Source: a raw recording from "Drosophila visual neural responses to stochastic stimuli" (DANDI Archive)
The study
The authors altered ion channel expression in single cell types of the fly's motion-detection circuit and asked how the timing of excitatory and inhibitory inputs sets the speed tuning of motion detection. Direction-selective T4 cells (light edges) receive excitation from Mi1 and Tm3 and inhibition from Mi4 and CT1.

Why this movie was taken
It is one of many recordings of Mi1 neurons in control and channel-manipulated flies, collected to measure their activity during visual stimulation; it was not chosen for what it shows. A living female fly with a dominant-negative Shaker potassium channel in Mi1 was imaged in the optic lobe by two-photon microscopy (930 nm). Mi1 expresses GCaMP6f, brighter when calcium rises. One grey fluorescence panel; no structures are labelled. The clip is 195 frames over 0-59.69 s, about 0.31 s apart, each averaging 4 raw frames (5373-6152 of 10105) at a stated 13 Hz, so faster changes are blurred. Contrast is fixed; smoothing is 1 px. Stored frames appear already motion-corrected, so margins or jumps can be artefacts; bleaching is uncorrected. Stripes or uniform background flicker are probably stray stimulus light. Scale, orientation and the stimulus during the clip are not recorded.

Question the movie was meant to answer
How does calcium in Mi1 neurons of this genotype vary over time during a visual stimulus session?

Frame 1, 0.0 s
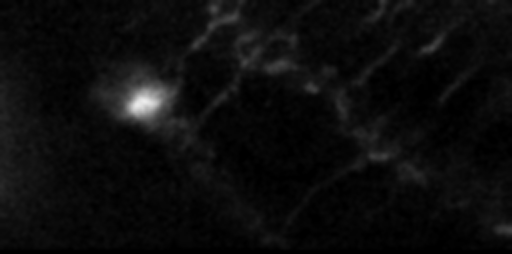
Mi1 neurons are columnar cells of the fly medulla, one for each point in visual space. From other work, L1 releases glutamate onto Mi1 through inhibitory chloride channels, so when light brightens and L1 hyperpolarises, Mi1 is released from inhibition and depolarises. Calcium then enters, and its cholinergic terminals in the deepest medulla layers excite T4 dendrites. Shaker normally carries a fast, inactivating potassium current that opposes depolarisation. The dominant-negative subunit should weaken it, possibly changing the size or timing of Mi1 responses and so of T4's excitatory drive. GCaMP6f reports the calcium, though averaging to about 0.31 s will hide fast kinetics.

At this moment most Mi1 processes hold low to moderate calcium: thin, roughly parallel neurites, probably the columnar axons, are dim, and they meet slightly brighter, knotted stretches that form a curved band, probably arbors or boutons lined up in one medulla layer. A second, fainter band lies beyond it, joined to the first by thin neurites. One compact site far outshines the rest and has a diffuse halo. It could be an arbor or cell body with high calcium, or dense labelling, or a non-neuronal autofluorescent source; a single frame cannot separate high calcium from high indicator content.

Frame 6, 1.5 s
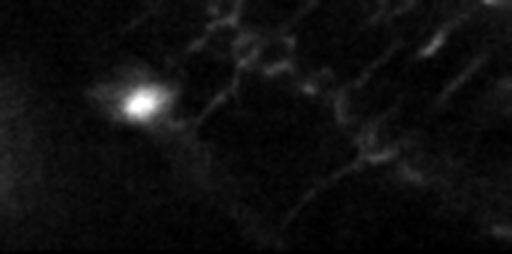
Mi1 calcium stays low along most of the arbor band, with no common rise across columns, so nothing here looks like the shared response a full-field brightening should evoke. A few places do change late. One short neurite segment beyond the band, on the side away from the compact bright site, is steady at first and then nearly doubles by 1.5 s. Its neighbour brightens with it, by a smaller amount, and a bright point farther out along the same run of neurites more than doubles. The compact site gains about a quarter.

Local calcium entry in a few columns is the better reading, since each Mi1 neuron views its own point in space and would depolarise when that point brightens, and the ring-like arbors at the near end of the band end where they began. A small shift of the brain through the focal plane may add to it, because some thin neurites also change in visible length while the second, fainter band dims. The compact site's rise does not settle whether it is neuronal.

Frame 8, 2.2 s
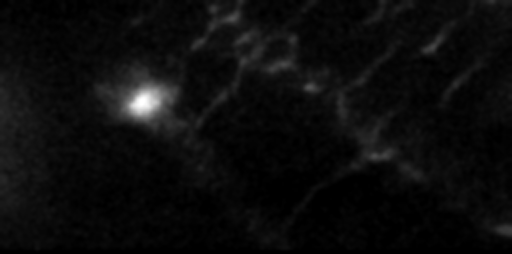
Mi1 calcium shows no sustained rise shared by all columns. The neurite segment that had brightened beyond the arbor band loses about 40% of its signal over 0.6 s, and the bright point farther out along the same run of neurites falls by more than half. If those were local calcium entries, pumps and exchangers clearing calcium could account for the fall, since GCaMP6f in other preparations also dims within a few tenths of a second.

While those sites fade, the neurite nearer the band brightens by about a fifth and a process at the far end of the band brightens too. A small focal shift could exchange processes in this way, and some outlines do change. But neighbouring columns lit at slightly different moments would also rise and fall out of step, so the exchange does not by itself count against calcium. The compact site holds at first, then its core weakens at the last sample, so its earlier rise was not the start of a lasting response. Its identity stays open.

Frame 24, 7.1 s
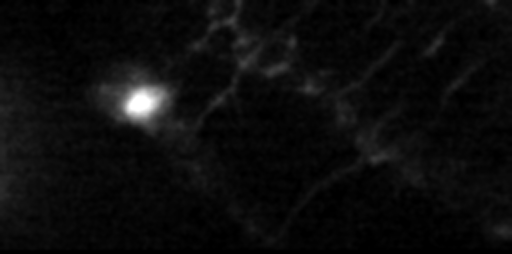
Mi1 calcium shows no shared rise over these five seconds, and the neurite beyond the arbor band that had brightened stays down. It falls to about half its usual level by 5.2 s and stays low except for a brief partial recovery near 6.5 s, as expected if local excitation of that column had ended and calcium had been cleared. Its outer neighbour is also dim around 4.3 to 5.8 s.

One bouton-like spot in the band fades by 4.6 to 5.5 s, nearly doubles at 6.2 s and weakens again within half a second, which could be a short local calcium signal, though a flicker this brief could also be movement.

The compact site swings without building: its core is strongest at 3.4 s, slips back by 3.7 to 4.6 s, and jumps up again at 7.1 s from a low value one sample earlier. Such quick swings of about 10%, with parts of the halo thinning, fit small movements through focus better than slow calcium accumulation. Its identity remains open.

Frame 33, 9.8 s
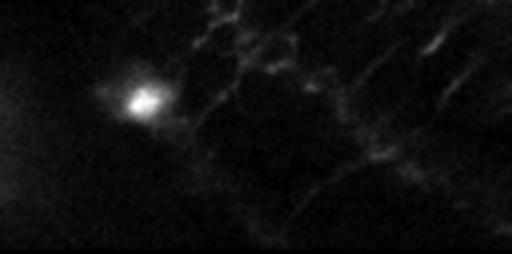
Two neighbouring Mi1 neurites beyond the arbor band brighten together at the end of this interval, the clearest candidate yet for a calcium response. The inner one is dim through 9.2 s, then more than doubles by 9.8 s; the outer one doubles over the same 0.6 s. They are the same pair that rose and faded earlier. If these are adjacent columns, light brightening over neighbouring points in space could relieve both cells of L1's inhibition and let calcium in together. The neurite nearer the band does not brighten comparably, so the rise is local. Most of the band's arbors change far less, although the bouton where the curved neurite joins the band also gains modestly, so a general return to focus is not a sufficient cause.

The compact site did not keep building after 7.1 s. It fluctuates by about 10%, is high at 8.9 s and lower at 9.2 s, and does not step up with the pair. Small tissue movements could produce these swings, and its identity remains unknown.

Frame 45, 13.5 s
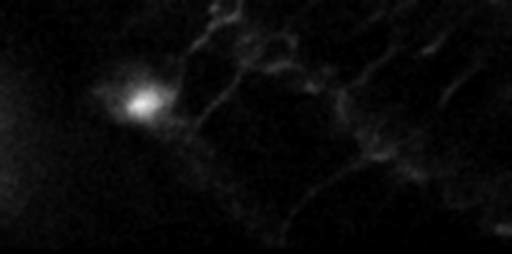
The two Mi1 neurites beyond the arbor band keep their raised calcium for roughly three and a half seconds, in pulses, and then fall together. The inner one peaks at 10.2 to 10.8 s; the outer one stays high and is strongest near 11.7 s. Both brighten again at 12.9 s, and by 13.5 s both are back to about two thirds of their usual level. Rising, pulsing and ending in step strengthens the idea of joint excitation of adjacent columns, perhaps by light that lasts or flickers over neighbouring points in space. The band's far-end process is also bright around 11.7 to 12.9 s, so more than one part of the tissue may be taking part, while the neurite nearer the band changes little.

Movement also acts here. At 12.3 and 13.5 s the compact site, the ring-like arbors beside it and the pair all dim at once, which is better explained by a brief shift of the brain than by calcium. At 12.3 s a thin process leading from the neighbouring arbor toward the site's edge is easier to follow. It could link the site to an Mi1 neuron or merely pass beside it, so the site's identity is still open.

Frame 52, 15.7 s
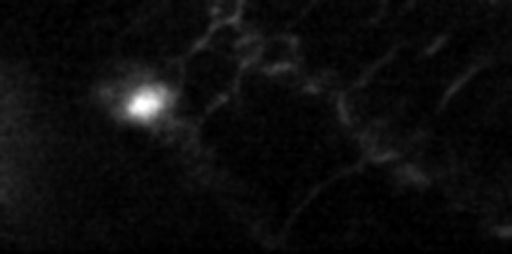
One of the two Mi1 neurites beyond the arbor band, the outer one, now raises its calcium without its neighbour. It is faintest at 14.2 s, doubles by 14.8 s and is brighter still at 15.7 s, while the inner neurite stays at about half to two thirds of its usual level. A bouton of the band just past the curved neurite's junction brightens with the outer neurite by 15.4 to 15.7 s. If they share a column or lie in adjacent ones, light brightening over that point in space could depolarise them while the inner neurite's point stays dark. The pair therefore reports separate columns and need not always act together.

The compact site also recovers, from subdued at 14.2 s to normal by 14.8 to 15.7 s, but the arbors beside it recover in parallel and by a similar amount, and the neurite beside it becomes kinked and shorter. That points to tissue moving back rather than to a calcium rise at the site, so I do not count it as a distant partner of the outer neurite. Its identity remains unknown.

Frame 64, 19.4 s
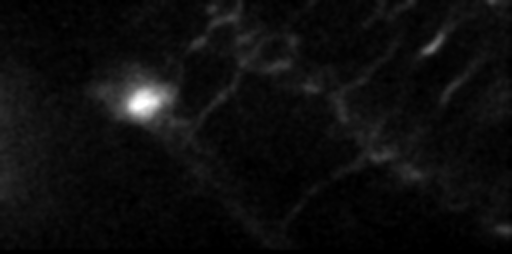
The strongest candidate for calcium entry so far is the inner Mi1 neurite beyond the arbor band. It is low through 18.2 s, partly recovers by 18.8 s, then brightens about two and a half times between one sample and the next at 19.1 s and holds that level at 19.4 s. The bright point farther out along the same side rises with it. A step this fast fits depolarisation of a column by local brightening, and it comes about ten seconds after the pair's joint rise began at 9.5 s, so a repeating visual stimulus is possible.

The outer neurite follows a different course: it is high from 16.3 to 17.2 s, drops, and then rises again with the inner one by 19.4 s. Near 17.5 s parts of the arbor band also weaken, perhaps through a brief movement. At 19.4 s fainter neurites along the same side emerge, and a thin diagonal trace shows beside the compact site, so a slightly different depth may contribute. The compact site dips at 16.9 to 17.5 s and recovers by 18.2 s while the inner neurite is still dim, so it follows its own timing.

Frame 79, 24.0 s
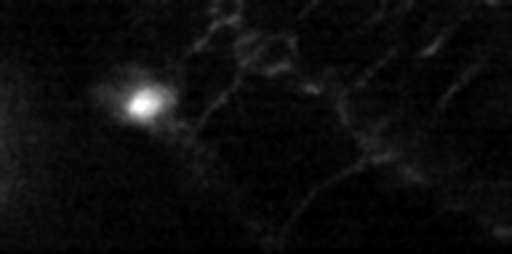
The inner Mi1 neurite gives up its brightening gradually: it is still strong at 20.0 s, back to its usual level by 20.9 s, and rises again in short pulses at 22.5 and 23.1 s before fading by 24.0 s. A fall over about a second and a half is slower than GCaMP6f alone would need, so calcium entry probably continued for a while, as it could under maintained or flickering light.

Near 22 to 23 s other columns take part. The outer neurite and the band's bouton just past the curved neurite's junction are strong at 22.5 s, and the neurite nearer the band reaches about one and a half times its usual signal from 22.5 to 23.4 s, its first clear rise. Neighbouring columns brightened at slightly different moments would behave in this way. The ring-like arbors at the near end of the band show no matching rise. The compact site dips at 20.3 to 20.9 s and recovers by 22.5 s, when the neurite beside it is again kinked and shortened, so movement probably explains its swing and may add a little elsewhere.

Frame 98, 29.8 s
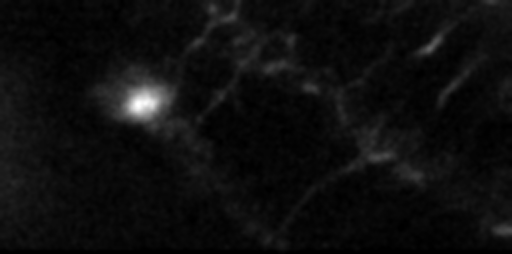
Several Mi1 processes raise their calcium together at the end of this interval, the first rise clearly shared by neighbouring columns. Both neurites beyond the arbor band are low from about 24.6 to 28.3 s. The outer one starts up at 28.6 s and the inner one triples in one sample at 29.2 s; both are at about twice their usual level by 29.5 s. Within the next half second the bouton where the curved neurite meets the band doubles, and the curved neurite, its thin branch and the process at the band's far end brighten as well. Light brightening over this group of points in space could release these columns from L1's inhibition almost together. It comes ten seconds after the step at 19.1 s and about twenty after the one at 9.5 s, as a repeating stimulus would give.

The neurite nearer the band stays faint and the ring-like arbors near the compact site barely change, so neither overall brightness nor a simple return to focus accounts for it. The compact site goes its own way: its core is strong at 27.1 s while the pair is dim, and weaker at 29.8 s when they are bright. The neurite beside it bends again at 27.1 s, so movement probably contributes to the core's swings.

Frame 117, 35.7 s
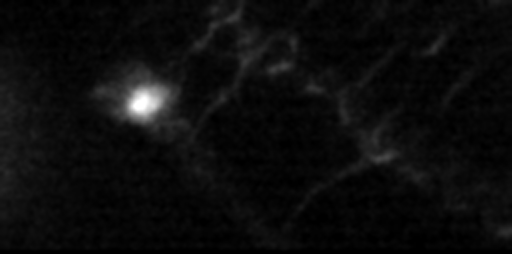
The rise that began near 29 s is the largest and most widespread of the movie so far: calcium stays high in several neighbouring Mi1 columns for five to six seconds and then falls. Both neurites beyond the arbor band remain bright to about 32.9 s, the inner one flares once more at 33.8 s, and both are low by 34.8 to 35.4 s. The junction bouton and the thin branch beside it are already strong from 30.8 s and hold to about 35 s; the process at the band's far end peaks near 32.6 s.

The columns do not keep the same time. The curved neurite is raised from 30 s but strongest at 33.5 to 34.8 s, at more than twice its usual level, and the neurite nearer the band brightens only at 33.8 to 34.8 s. An exchange of processes like this could come from a focal shift, but it also follows if light reaches different points in space in turn, and the overlap of early and late processes favours that. From other work, Mi1 calcium holds a plateau during a 5 s light flash [PMC6845231], comparable to this duration.

The compact site keeps fluctuating independently, with its core weak at 30.8 and near 32.3 s and strong at 33.8 s.

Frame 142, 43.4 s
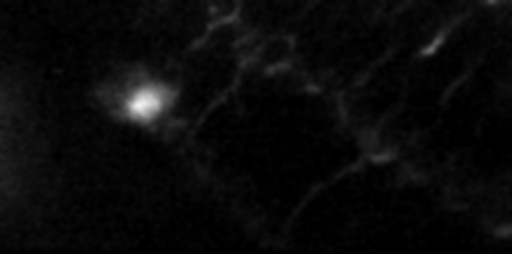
The inner Mi1 neurite beyond the arbor band repeats its cycle. Calcium is low from 35.4 to 38.8 s, steps up at 39.1 to 39.4 s, ten seconds after the last shared onset, and then comes in pulses, with peaks at 39.4, 41.2 and 43.1 s and dips between them. The bright point farther out on the same side follows. Repeated local brightening of that column's point in space could keep admitting calcium. The outer neurite joins the pulses near 41.2 and 43.1 s but less strongly and is weak again by 43.4 s, so the two columns share only part of the drive this time.

The curved neurite again comes later: it is dim at 39.7 s, climbs from 41 s, doubles by 42.5 s and has largely fallen by 43.4 s, with a smaller rise in its junction bouton. That repeats the order seen in the previous cycle, as expected if light reaches the columns in turn. Focus could add to it, but a chance shift need not keep this order.

The compact site peaks at 39.4 s, falls quickly and then mostly stays lower, apart from a brief recovery at 42.8 s, so it does not follow the neurites.

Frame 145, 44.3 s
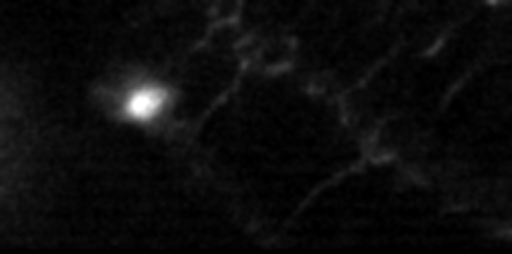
The calcium pulses in the inner Mi1 neurite beyond the arbor band now end. It dims progressively after 43.4 s and by 44.3 s has lost half its signal, about five seconds after this episode began. Calcium clearance after local excitation could act this fast with GCaMP6f. The outer neurite was already low and stays so, so there is nothing left for the pair to lose together.

The curved neurite and the thin branch at its junction remain visible, and the neurite nearer the band is slightly clearer. Much the same combination accompanied the inner neurite's fading around 34 to 35 s. A return of the brain to a similar depth could explain that, but so could a repeating stimulus that reaches these columns later than the inner neurite's, so the recurrence does not count against a calcium response.

The compact site's core recovers unevenly, weaker at 44.0 s and strong at 44.3 s, while its halo thins on one side. Calcium entry there is possible if the site is neuronal, but small movements are enough, and inhibition between the two places need not be invoked.

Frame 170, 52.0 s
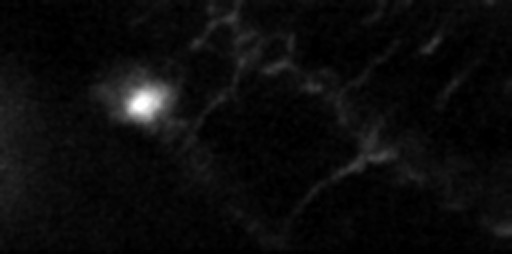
Two Mi1 neurites beyond the arbor band raise their calcium together again, on the same ten-second rhythm. Both are low to 48.9 s, step up at 49.2 s, are at nearly twice their usual level by 49.5 to 49.8 s, stay strong to 51.1 s and fall to about their usual level by 52.0 s. The bright point farther out flares at 50.2 s, the brightest it has been. Local brightening at neighbouring points in space could depolarise these columns for two to three seconds, with calcium then cleared. The rise is less widespread than the one that began near 29 s: the neurite nearer the band hardly changes, and the junction bouton is dim at 49.5 s and brightens only at 50.8 s.

The curved neurite and its thin branch again come later, still dim at 50.5 s and at twice the usual level by 52.0 s as the pair fades. This is the third cycle in a row with that order, which a repeating stimulus reaching the columns in turn would produce. A depth change may contribute, as the diagonal trace beside the compact site appears at 49.5 s. The compact site stays comparatively steady, so it offers no sign of shared drive.

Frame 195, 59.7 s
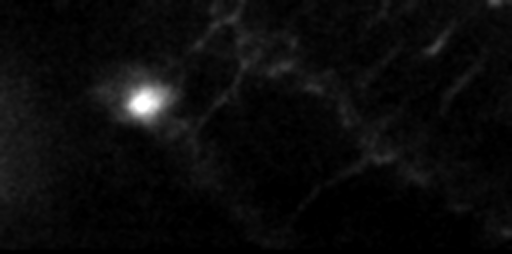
The two outlying Mi1 neurites give one more joint pulse of calcium at 53.5 s, while the curved neurite is still at twice its usual level, and then all three fall by 54.5 s. This late pulse, about four seconds after the onset at 49.2 s, resembles those near 12.9, 33.8 and 43.1 s in earlier cycles, so the light probably changed again within each cycle.

The columns then stay quiet for about five seconds. The pair is lowest around 57.5 s and turns up again only from about 59 s, modestly, ten seconds after the last onset. The clip ends there, so this last rise is seen only at its start. The process at the band's far end fades to the end and does not join, and the neurite nearer the band is faint from 57 s. The curved neurite flickers up briefly at 58.5 s.

The compact site dips at 54.5 s and is strong at 56.0 to 56.3 s, in the quiet phase of the neurites, again showing no common drive.

Without the stimulus record these cycles cannot be assigned to a particular pattern of light, and without a control fly they cannot show how weakened Shaker current alters Mi1 responses.

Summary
Mi1 neurons carry light-increment signals, one cell per point in visual space, and excite T4. From other work, brightening relieves L1's glutamatergic inhibition, so Mi1 depolarises and calcium enters; the dominant-negative Shaker subunit should weaken a current opposing that depolarisation.

Here, thin Mi1 neurites join a band of arbors, and a group of neighbouring columns raises its calcium about every ten seconds. Two neurites beyond the band show it best, the inner one most regularly: rises begin near 1.2, 9.5, 19.1, 29.2, 39.1 and 49.2 s and end within about one and a half to five seconds, often with a second pulse some four seconds after onset. A further rise starts near 59 s. The outer neurite keeps part of this rhythm but also rises alone at 14.8 to 17.2 s. The largest episode, 29 to 35 s, also involves the curved neurite, its junction bouton and branch, and the band's far end. In the last three complete cycles the curved neurite is strongest later than the pair. The ring-like arbors at the other end of the band hardly take part. The very bright compact site fluctuates by about 7% with no clear rhythm and no shared timing.

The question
The movie answers this in part. Mi1 calcium in this genotype varies as a ten-second cycle in part of the field, with the inner neurite averaging about 1.4 to 1.6 times its usual level in the high phase and 0.6 to 1.0 in the low phase. Another recording of this same fly, and those of three other flies examined, one a control, show a cycle of the same length, so it is probably set by the visual stimulus. The stimulus record is missing, so this remains an inference.

Movement adds to the signal: the tissue shifts slightly on a similar cycle, but in-plane shift accounts for less than a quarter of the changes in the responding neurites. Depth change is not fully excluded. The ring-like arbors lose about 15 to 20% over the minute, perhaps by bleaching or drift. Averaging blurs fast kinetics. A control movie shows the same cycle length, but one clip of different columns cannot measure the effect of weakened Shaker current.

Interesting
1. The ten-second cycle, with rises of up to about five seconds and quiet gaps, resembles alternating light and dark periods. From other work, Mi1 calcium rises to a 5 s flash, then falls to a plateau within 2 s [PMC6845231]. Confidence is fairly high that the stimulus sets the rhythm, low on what it was. Aligning the raw traces to the stimulus record would test it.

2. The curved neurite, and sometimes the neurite nearer the band, peak later than the outlying pair. Light reaching different points in turn would do this, and so might a regular depth change. I favour the stimulus, with moderate confidence. A calcium-insensitive red reporter in Mi1 with volumetric imaging would separate them.

3. The compact site lies beyond the fainter second band, the same side on which a rounded, cell-body-like profile lies in another fly of this genotype. It could be an Mi1 cell body with much indicator, but it is unusually bright and shows no clear rhythm, so autofluorescent tissue remains possible. Tracing it in a depth stack, measuring its emission spectrum, and imaging flies without GCaMP would help.

